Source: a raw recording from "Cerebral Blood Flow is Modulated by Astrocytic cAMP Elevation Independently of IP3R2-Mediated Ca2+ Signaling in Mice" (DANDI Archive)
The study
The authors put bPAC, a bacterial enzyme that makes cAMP under blue light, into mouse cortical astrocytes using AAV. They ask whether a rise in astrocyte cAMP changes blood vessel diameter, and whether that needs calcium release through the IP3 receptor type 2.

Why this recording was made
It is one of several two-channel recordings of bPAC mice, made to follow astrocyte cAMP and calcium in the same field around a blue-light stimulus. Male C57BL/6J mouse, 11 weeks, somatosensory cortex, two-photon imaging (980 nm), session labelled region 5. Left: Pink Flamindo, brighter when cAMP rises. Right: GCaMP, brighter when calcium rises. Whether the mouse was awake is not stated. Stored frames 1-150 of 200 are shown; each clock 'second' is one frame, and the real interval and scale are unknown. Both channels go dark at 36 to 38 on the clock, probably detector shielding during the blue pulse, whose time is not stored. Panels are smoothed, each with its own fixed contrast; motion and bleaching are uncorrected. Flickering grain and fine ripples are detector noise. It was not chosen for what it shows and may be uneventful.

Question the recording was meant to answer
Do the astrocyte cAMP and calcium signals differ before and after the blue light, and if so where, when and in which direction?

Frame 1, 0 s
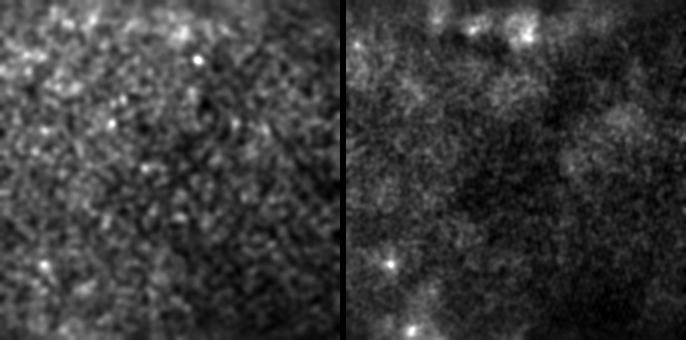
Astrocytes in the mouse somatosensory cortex are at baseline here, before the presumed blue pulse. Their fine branches fill the space between neurons, and their endfeet wrap blood vessels, so they can link local activity to vessel tone. Calcium in these cells commonly rises when Gq-coupled receptors generate IP3, which opens IP3R2 on the endoplasmic reticulum. cAMP normally comes from the cells' own adenylyl cyclases, acts through PKA and Epac, and is broken down by phosphodiesterases. bPAC bypasses the receptors and makes cAMP directly from ATP under blue light, so the experiment can ask whether cAMP alone moves calcium.

Pink Flamindo gives a weak, grainy signal, somewhat stronger toward one side of the field, with no cell outlines, so resting cAMP cannot be assigned to individual astrocytes. GCaMP is patchier: a cluster of bright bodies at one edge and two compact spots near the opposite edge stand out from diffuse signal that is probably fine processes. These may be somata or endfeet with more calcium, or simply more sensor. One compact spot appears in both channels, so it could be a cell carrying both sensors, autofluorescence or bleed-through. The dim central region may hold a vessel or poorly labelled tissue. One frame cannot show whether calcium is changing.

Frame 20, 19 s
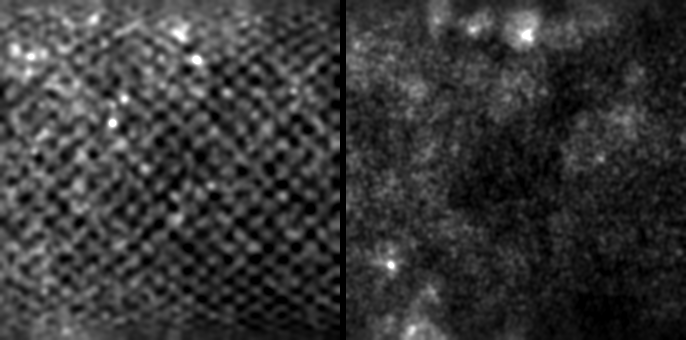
The astrocytes stay at rest through this interval, with no sustained rise or fall in either messenger. In GCaMP, the cluster of bright bodies at the edge, the compact spots opposite and the diffuse patches all persist, so these are real structures. No calcium wave spreads from them. The body beside the lower spot varies in shape and brightness but returns, which fits slight tissue or focus movement better than a calcium transient. Resting astrocytes often show small, local calcium events in their fine processes, but this grain could hide them.

Pink Flamindo has no cell-wide change either, since the lattice is detector interference, not cAMP. A few puncta keep their positions without clear GCaMP counterparts. They are probably aggregated sensor or autofluorescent lysosomal material, since freely diffusing cAMP would not be expected to stay so sharply confined. The spot I described as shared between channels is inconsistent in Pink Flamindo, so evidence that one cell carries both sensors is weaker than I suggested.

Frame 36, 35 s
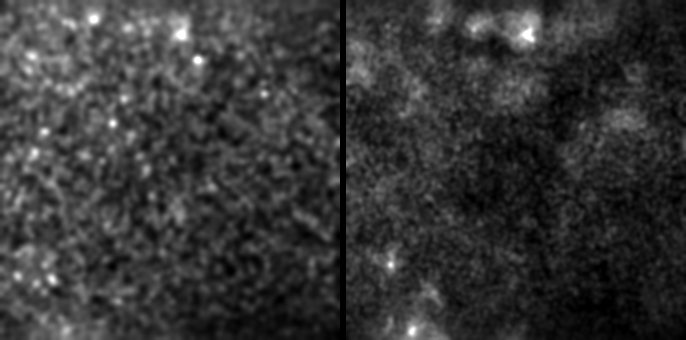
The astrocytes are still at rest, so this closes the baseline just before the detectors go dark. GCaMP keeps the same bright bodies and diffuse patches, and their small changes in brightness and outline are no larger than the frame-to-frame flicker. No calcium transient or wave is detectable. Pink Flamindo shows no sustained drift either, so if the 980 nm laser or bPAC's dark activity is making cAMP, phosphodiesterases probably balance it. A steadily raised baseline would look the same, and could leave the sensor less room to respond.

I should correct my doubt about shared signal: a Pink Flamindo spot recurs at the brightest GCaMP body, and a fainter one at the compact body on the opposite edge. These may be astrocytes carrying both sensors, though bleed-through or broad autofluorescence would also fit. Other sharp puncta remain in Pink Flamindo alone, which still fits aggregates or lysosomal material. The shared bodies are therefore the best places to compare both messengers after the pulse.

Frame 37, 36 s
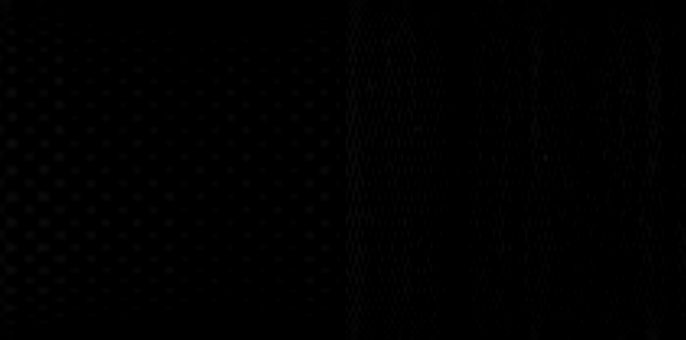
The astrocytes are probably receiving the blue pulse now, but their response is hidden. Pink Flamindo and GCaMP vanish together within one frame, along with the puncta I attributed to aggregates or lysosomes. A fall in cAMP or calcium could not do that, because unbound sensors and autofluorescence still emit some light, so this is detector shielding. The regular lattice that remains without tissue signal supports my reading of it as electronic interference.

If the pulse is on, blue light should be exciting the flavin in bPAC's BLUF domain, switching on the attached cyclase. In other work this takes seconds or less, and the enzyme stays active for some tens of seconds in the dark, so cAMP could keep building until phosphodiesterases catch up. Any calcium release would have to follow through PKA, Epac or a signal from neighbouring cells. A brief calcium transient could begin and end unseen here.

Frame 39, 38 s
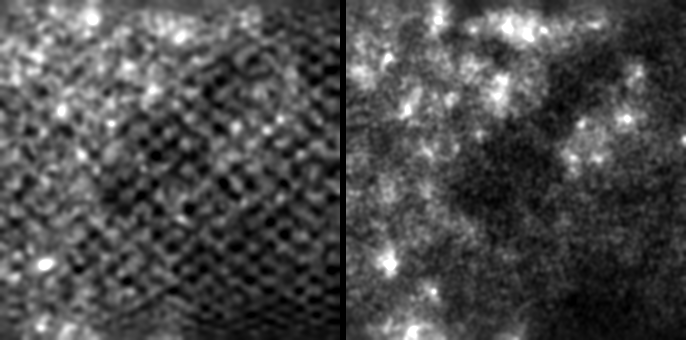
Astrocyte calcium is already raised across the field when the tissue comes back into view. GCaMP averages about 84% above baseline, most of the labelled area exceeds its earlier flicker, and the established bodies are joined by many bright patches in deeper tissue and along the haze beyond the dim centre. The bodies sit where they sat before, so displacement does not explain it. Shielding alone is also a poor explanation: in a recording from another mouse, one earlier blank frame is followed by no rise. Release from endoplasmic reticulum through IP3R2 in many processes at once is a likely source. The rise began unseen, so its first site and any wave front are lost.

Pink Flamindo is also up, by about 22%, and the gain is strongest where GCaMP gained most. If bPAC was activated, cAMP should be accumulating now, but GCaMP light leaking into the Pink Flamindo channel would give the same pattern, so calcium could pass for cAMP here.

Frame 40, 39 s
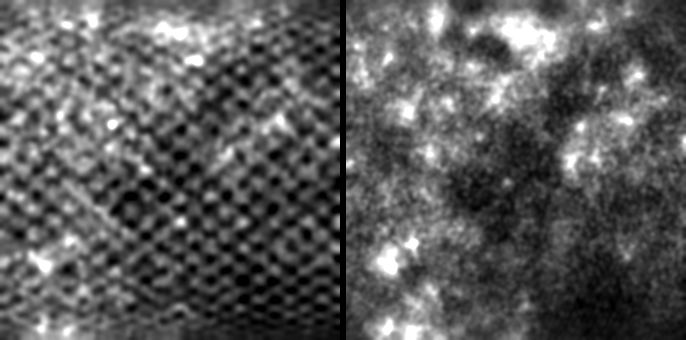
Astrocyte calcium rises further, and almost all of the labelled tissue takes part. GCaMP now averages nearly 2.5 times its baseline, and the brightest areas reach the top of the display range, so this is a minimum. The largest body of the edge cluster roughly doubles, the rim of the haze beyond the dim centre rises nearly fourfold, and a site beside the inner compact body almost fivefold. Such unequal gains fit differing calcium release in separate cells and processes better than a uniform gain change. The whole field slides by only a pixel or two, too little to brighten every region, although axial movement could alter some shapes. Sites rise together without a travelling front, which suggests a shared trigger rather than one wave.

Pink Flamindo brightens broadly, to about 39% above baseline, and its map of change closely matches that of GCaMP. A constant leak of roughly 15% of the GCaMP change would explain most of it, so a cAMP rise could contribute but cannot be separated in this frame.

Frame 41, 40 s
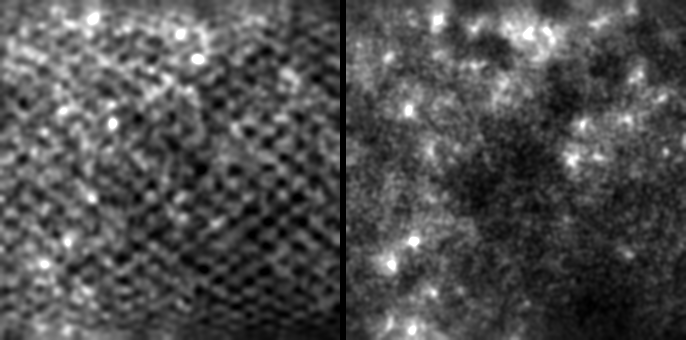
Astrocyte calcium has begun to fall but is still high. GCaMP averages about 89% above baseline, and nearly four fifths of the labelled area remains above its earlier flicker. The decline is uneven: one site near the lower compact bodies holds at about four and a half times its baseline, the haze beyond the dim centre stays at more than double, and one body in the edge cluster is nearly back. SERCA and plasma-membrane pumps clearing calcium at different rates in different compartments would give this. The field shows no measurable sideways shift at this moment, so tissue movement is a weaker explanation.

Pink Flamindo is falling more slowly, and is still about 30% above baseline. Leakage of GCaMP light should shrink in step with GCaMP, so part of what remains may be a real cAMP rise that outlasts the calcium. Several sharp puncta coincide in both channels and still fit shared labelling, leakage or broadly fluorescent lysosomal material. Those bodies alone would be poor reporters, but the broad signal between them is raised too.

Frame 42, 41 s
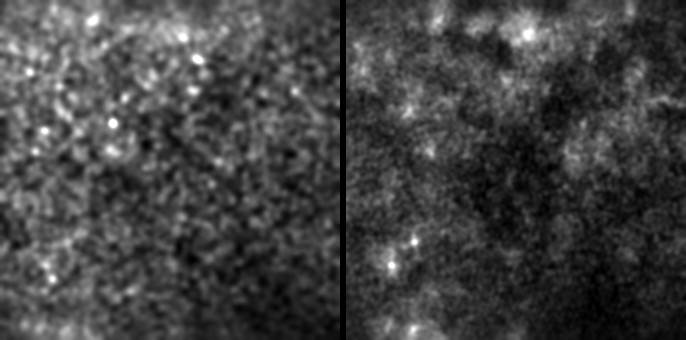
Astrocyte calcium is returning towards rest: GCaMP has dropped to about a third above baseline, and only about a third of the field still exceeds its earlier flicker. The rim of the haze and the site beside the inner compact body remain the most raised, while the lower compact body is already back. The fading of fine patches is therefore mostly calcium clearance, at different rates in different places, and the steady position of the bodies gives no sign that the tissue has moved.

Pink Flamindo now parts company with GCaMP. It remains about 19% above baseline across the tissue, more than twice what the earlier leak between channels would predict, and the puncta are not the cause because the broad signal is raised. This is the first frame in which a cAMP rise is the better reading, since cAMP made by bPAC would be expected to outlast a fast calcium transient. Reversible brightening of Pink Flamindo's mApple fluorophore by blue light is an alternative; in the related sensor R-GECO1 it fades within about a second (PMC3586699).

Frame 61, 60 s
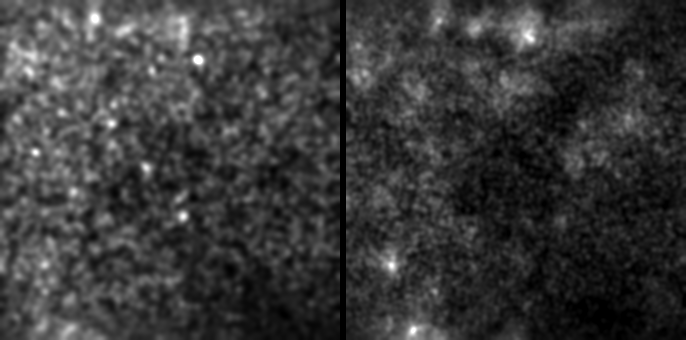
Astrocyte calcium completes its fall to near baseline by about 44 s, then rises again in two smaller episodes. At 52 and 53 s one site beside the inner compact body flares alone to about double its resting level and fades. At 56 to 59 s many sites join in: deeper patches first, then the haze beyond the dim centre and the edge cluster, with the field about 17% above its surroundings in time. By 60 s it has subsided. The tissue stays in register throughout, so these are probably spontaneous calcium events of the kind astrocytes show at rest or during arousal, rather than focus shifts. Their timing does not tie them to the pulse.

Pink Flamindo behaves differently. It stays about 8% above baseline from 43 to 54 s, when GCaMP is only about 5% up and leakage could supply under 1%, and then sinks to about 3% by 60 s. A slow cAMP rise decaying as phosphodiesterases catch up would look like this. The change is small, so slow sensor drift remains possible. Two of the brightest puncta persist without clear GCaMP partners, which fits aggregated sensor.

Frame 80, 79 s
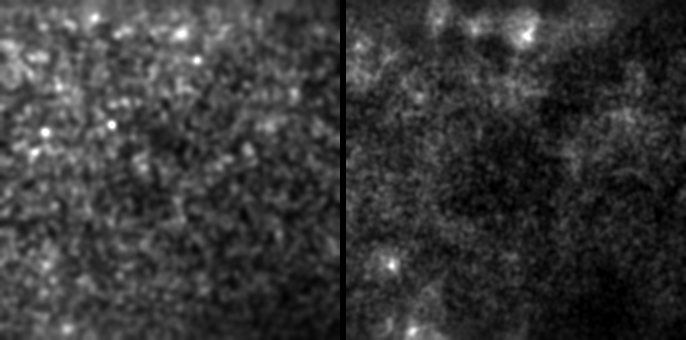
Astrocytes bring both messengers back to their opening levels. Pink Flamindo, still about 3% above baseline at 60 to 64 s, is level with it from 65 s on, and GCaMP settles a few percent below it. If the earlier Pink Flamindo excess was cAMP made by bPAC, phosphodiesterases have now removed it. In GCaMP, the edge cluster, both compact bodies opposite and the haze beyond the dim centre persist throughout, with no delayed or spreading calcium response, although small events in fine processes could be missed.

The lattice from 69 to 73 s is interference. Pink Flamindo's affinity for cAMP is in the micromolar range, about 7 micromolar (PMC5544736), so a modest residual rise could stay below detection. A few puncta keep fixed positions, while others near the dim centre disappear. One that was dim at 60 s is bright again, so I should not have given that dimming weight: it was probably noise or focus. Its fixed, compact form still fits aggregated sensor better than diffusing cAMP.

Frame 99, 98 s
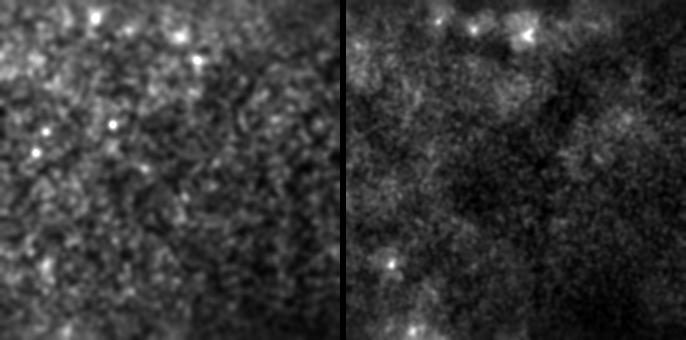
Astrocytes stay at rest: GCaMP remains within a few percent of its opening level, Pink Flamindo within about 2%, and neither shows an event. The edge cluster, both compact bodies opposite and the deeper haze persist, and the cores at 98 s are no brighter than before the pulse, so their sharp look reports neither release nor clearance of calcium.

The brain itself moves once. At 82 s the tissue slides by about 1% of the field width in both channels for a single frame and is back at 83 s. GCaMP does not rise with it, which shows that a sideways shift of this size does not by itself produce the widespread brightening seen after the dark period. A close pair of Pink Flamindo puncta and one of the brightest puncta dim in that same frame and recover, as small fixed bodies moved within or out of the focal plane would; diffusing cAMP would not. Some are probably aggregated sensor or lysosomal material, and cannot report cAMP reliably. The lattice from 91 to 96 s is interference.

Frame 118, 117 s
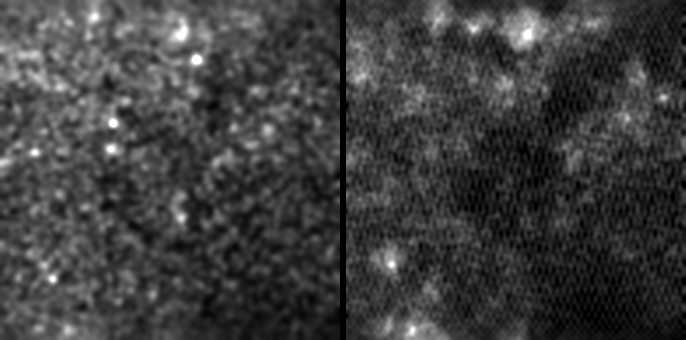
Astrocytes produce a second widespread calcium rise near the end of this interval, smaller than the one after the dark period. It starts at 113 s at the side margin nearest the better-labelled tissue, which peaks at 115 s almost 90% above rest. The nearer end of the edge cluster and the lower compact body peak at 116 s, along with the largest edge body, and the spots in the haze beyond the dim centre peak at 116 to 117 s. At 116 to 117 s the field averages about 28% above its surroundings in time. The order suggests spread or staggered recruitment across a few frames.

The tissue jerks by about 1% of the field width at 113 and 115 s, so the mouse may have moved. Calcium rises of this kind accompany locomotion in other work (PMC12293227). The movement itself is not the signal: an equal shift at 82 s brought no rise, and the tissue is back in place at 116 and 117 s.

Pink Flamindo gains only about 4%, no more than leakage would give, so no cAMP rise is shown with this event. One punctum stays bright while a neighbour sharpens at 117 s.

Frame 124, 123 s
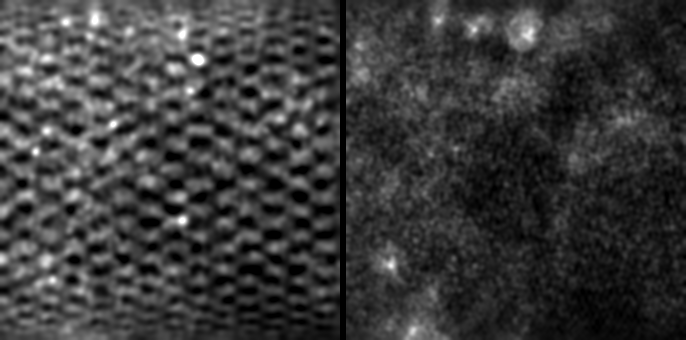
Astrocyte calcium settles straight back after 117 s, so the second rise lasts only a few frames, like the first. The sharp spots in the haze beyond the dim centre are the last to fade and are mostly lost by 119 s, leaving diffuse signal, while the edge cluster and both compact bodies opposite persist. At 123 s the largest edge body looks rounded, with a bright off-centre core. It is probably a soma with cytosolic sensor around a dimmer nucleus, though one grainy frame cannot settle that.

Pink Flamindo averages about 7% above its opening level here. A slow cAMP rise after arousal could do this, but the level had been creeping up for some time before the calcium event, and the lattice that grows from 119 s adds noise, so drift is as likely. The punctum that sharpened at 117 s is gone at 118 s and does not return, and the steadiest one dims at 121 and 122 s, then recovers, while GCaMP bodies stay sharp. Low photon counts probably contribute to this flicker.

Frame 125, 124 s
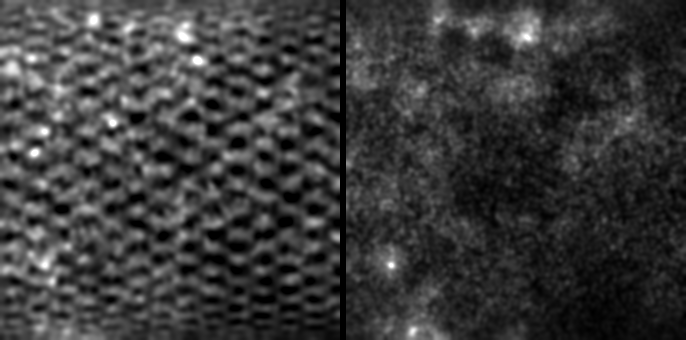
Astrocytes show no new response in either messenger. In GCaMP the edge cluster, both compact bodies opposite and the haze beyond the dim centre all persist, with no calcium wave or general rise. The largest edge body loses the rounded outline it had at 123 s but keeps its bright core, so my soma-and-nucleus reading is weaker: that shape may have been grain or a momentary focal plane.

Pink Flamindo puncta change in opposite directions within one frame. One beside the dim centre disappears and the steadiest one dims, while a nearby pair on the better-labelled side holds position, one of them brighter. A shared rise in cAMP would not be expected to do this, so photon noise or focus acting on small fixed bodies fits better. The spot at the largest GCaMP body brightens slightly, but GCaMP there does not, and the change is within the flicker. The interference lattice remains strong enough to hide a modest cAMP change.

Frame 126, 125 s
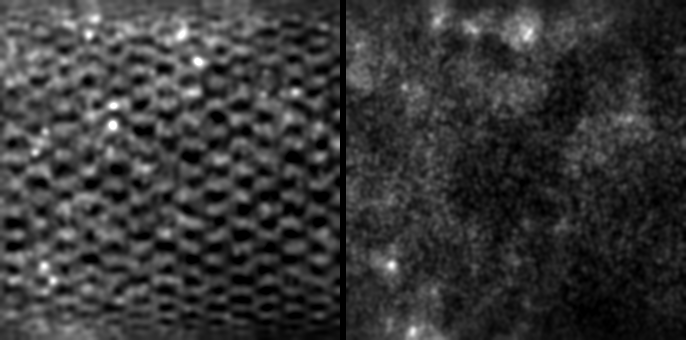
Astrocytes show no new response in either messenger. In GCaMP, the edge cluster, both compact bodies opposite and the haze beyond the dim centre persist, and one small spot sharpening in a deeper patch is within the usual flicker. The largest edge body again looks rounded around its off-centre core, so I gave too much weight to its loss of shape at 124 s; a soma with sensor-filled cytoplasm is again plausible, though a bright process or endfoot would also fit.

The Pink Flamindo puncta reverse their last change: the pair on the better-labelled side dims, while a nearby punctum brightens and a second appears close beside it, neither with a clear GCaMP partner. Opposite changes so close together argue against a shared cAMP rise. Small fixed bodies seen with few photons, or shifting slightly in focus, fit better. With the lattice still strong, a modest cAMP change would remain hidden.

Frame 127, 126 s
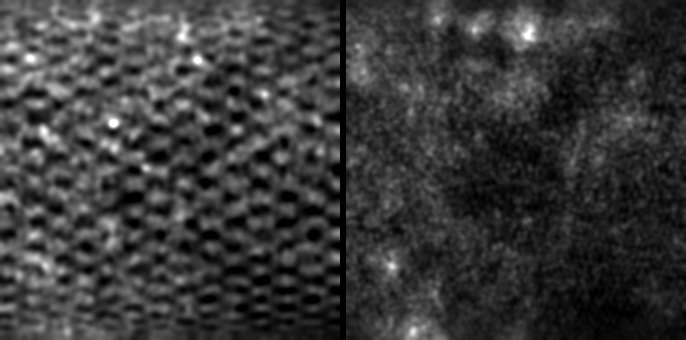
Astrocytes show no new response in either messenger. In GCaMP the edge cluster, both compact bodies opposite and the deeper haze persist. One smaller member of the cluster brightens slightly while the compact body nearer the deeper field dims, and neither change exceeds earlier flicker. No calcium wave or general rise links them.

In Pink Flamindo, the steadiest punctum stays bright, but the neighbour that appeared beside it at 125 s is already gone. I should not have grouped that neighbour with fixed bodies: a single-frame spot is more likely photon noise, whereas the lasting one still fits aggregated sensor. Pink Flamindo also fades at the nearer compact body as its GCaMP dims. Bleed-through, focus or chance could explain this, so it cannot be read as falling cAMP. With the lattice still strong, a late cAMP change is undetected rather than excluded.

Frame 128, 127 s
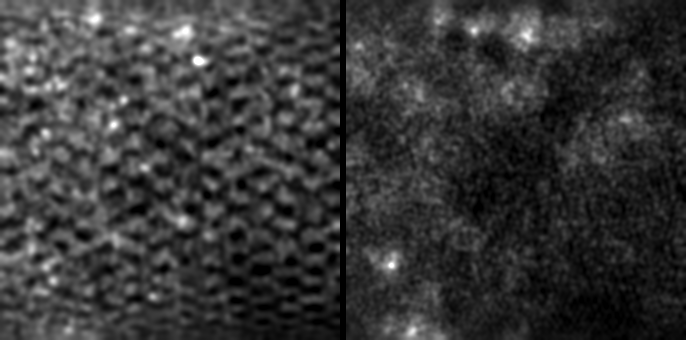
Astrocytes show no new response in either messenger. In GCaMP, the compact body nearer the deeper field recovers from its dimming at 126 s, with a small spot beside it. Two deeper patches and the haze beyond the dim centre become slightly more distinct, while the edge cluster persists. These small changes at separate sites stay within earlier flicker, so focus or noise fits better than IP3R2-dependent release, though one frame cannot exclude tiny local events.

Pink Flamindo does not clearly recover with GCaMP at that compact body, so I now give less weight to bleed-through as the cause of their shared fading at 126 s; chance is more likely. One bright punctum dims without moving, a fixed one nearby holds, and another closer to the edge cluster brightens, as expected of small stationary bodies rather than a shared cAMP rise. The lattice loosens over the better-labelled side without uncovering a broad brightening, but a modest cAMP change could still be missed.

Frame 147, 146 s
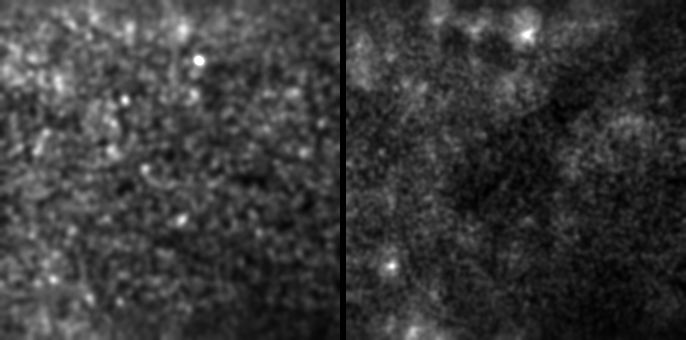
Astrocytes stay at rest, and the cAMP reading is now cleaner because the interference lattice is gone from 128 s. Pink Flamindo averages about 5% above its opening level, down slightly from the previous seconds, and no part of the field brightens abruptly. A small residual or renewed cAMP rise could give this, but slow sensor drift of the same size is as likely. In GCaMP, the edge cluster, both compact bodies opposite, the deeper patches and the haze beyond the dim centre persist within about 1% of baseline on average, so there is no further calcium rise or wave.

The dim centre continues as a dim band between the edge cluster and the haze. It could be a vessel lumen bordered by astrocyte processes, but its edges are too vague to judge diameter.

The steadiest Pink Flamindo punctum holds, while another flashes at 133 s, is lost at 136 s and returns in place by 143 s. Such recurrence fits a small fixed body, so at 126 s I was too quick to treat a single-frame appearance as a sign of noise.

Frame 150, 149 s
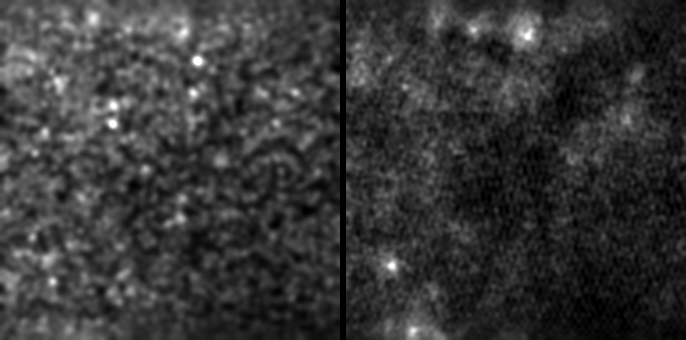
Astrocytes end the shown recording at rest, with no lasting change in calcium. GCaMP keeps the edge cluster, both compact bodies opposite and the haze beyond the dim centre at about their opening brightness. One smaller cluster member sharpens from 147 s, and a faint spot emerges beside the haze. Neither change spreads, so both fit focus or noise as well as tiny local release.

In Pink Flamindo, the steadiest punctum holds while two neighbouring puncta on the better-labelled side brighten together at 149 s, without clear GCaMP partners. One of them is a long-lived punctum that had dimmed for a few frames, so fixed bodies flickering fit better than a cAMP rise. The average signal is still about 5% above its opening level, which cannot be told from drift.

The lasting comparison therefore shows little, and the response lies in the seconds after the dark period: a large, brief calcium rise, and a smaller Pink Flamindo excess that outlived it. Because the rise began behind the shield, this recording cannot show whether cAMP climbed before calcium did, or whether IP3R2 was needed.

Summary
Astrocytes can raise calcium by releasing it from the endoplasmic reticulum through IP3R2. bPAC is meant to make cAMP in them directly under blue light, and phosphodiesterases then remove it. From 0 to 35 s both messengers stayed flat. Shielding then hid the tissue. When it returned at 38 s, GCaMP was about 84% above baseline; at 39 s it averaged nearly 2.5 times baseline and almost the whole labelled field was raised. It fell to about 89% above at 40 s and 34% at 41 s, and was near baseline by 44 s. Pink Flamindo rose by about 39% at 39 s but fell more slowly, staying about 8% up from 43 to 54 s and level with baseline from 65 s. Smaller calcium rises followed at 56 to 59 s and 113 to 117 s.

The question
Yes for calcium: it is higher after the dark period, across the field, for about six frames, and then no longer differs. The tissue barely moved, an equal or larger shift at 82 s gave no rise, and the same rise follows the presumed pulse in two more recordings of this field and in two other mice. In one of those mice an earlier blank frame gave none. In untreated mice, blue light alone did not raise astrocyte calcium (PMC5290324), so bPAC is a likely cause, but no recording here lacks bPAC.

For cAMP, a small rise is probable. Most of the 38 to 39 s brightening can be leakage from GCaMP, but leakage cannot explain the later 8%. A similar tail follows in one sibling recording and in one other mouse, not in a third mouse; the other sibling's baseline was too unstable to tell. Drift late in the movie reaches 5 to 7%. Whether cAMP came before calcium, and whether IP3R2 was needed, is not answered.

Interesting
1. Calcium peaked and cleared before the Pink Flamindo excess faded. bPAC-made cAMP may trigger a brief release that does not follow the cAMP level afterwards. Confidence is moderate for the order of decay, low for the mechanism. Light-only controls without bPAC, Pink Flamindo without GCaMP, and IP3R2-knockout mice would test it.

2. The 113 to 117 s rise began at one margin, reached the far side within about four frames and came with two jerks of the tissue. Arousal, acting through noradrenaline, could drive it; in other work an air puff raised astrocyte calcium without detectable cAMP (PMC6981284). Confidence is moderate. Locomotion and pupil records with an alpha-1 blocker would test it.

3. Two Pink Flamindo puncta without clear GCaMP partners recur in place from 0 to 149 s. They may be aggregated sensor or sensor held in lysosomes, which would report cAMP poorly. Confidence is moderate that they are fixed bodies, low about their identity. Lysosomal labelling, spectral imaging and forskolin, which should raise cAMP, would test this.

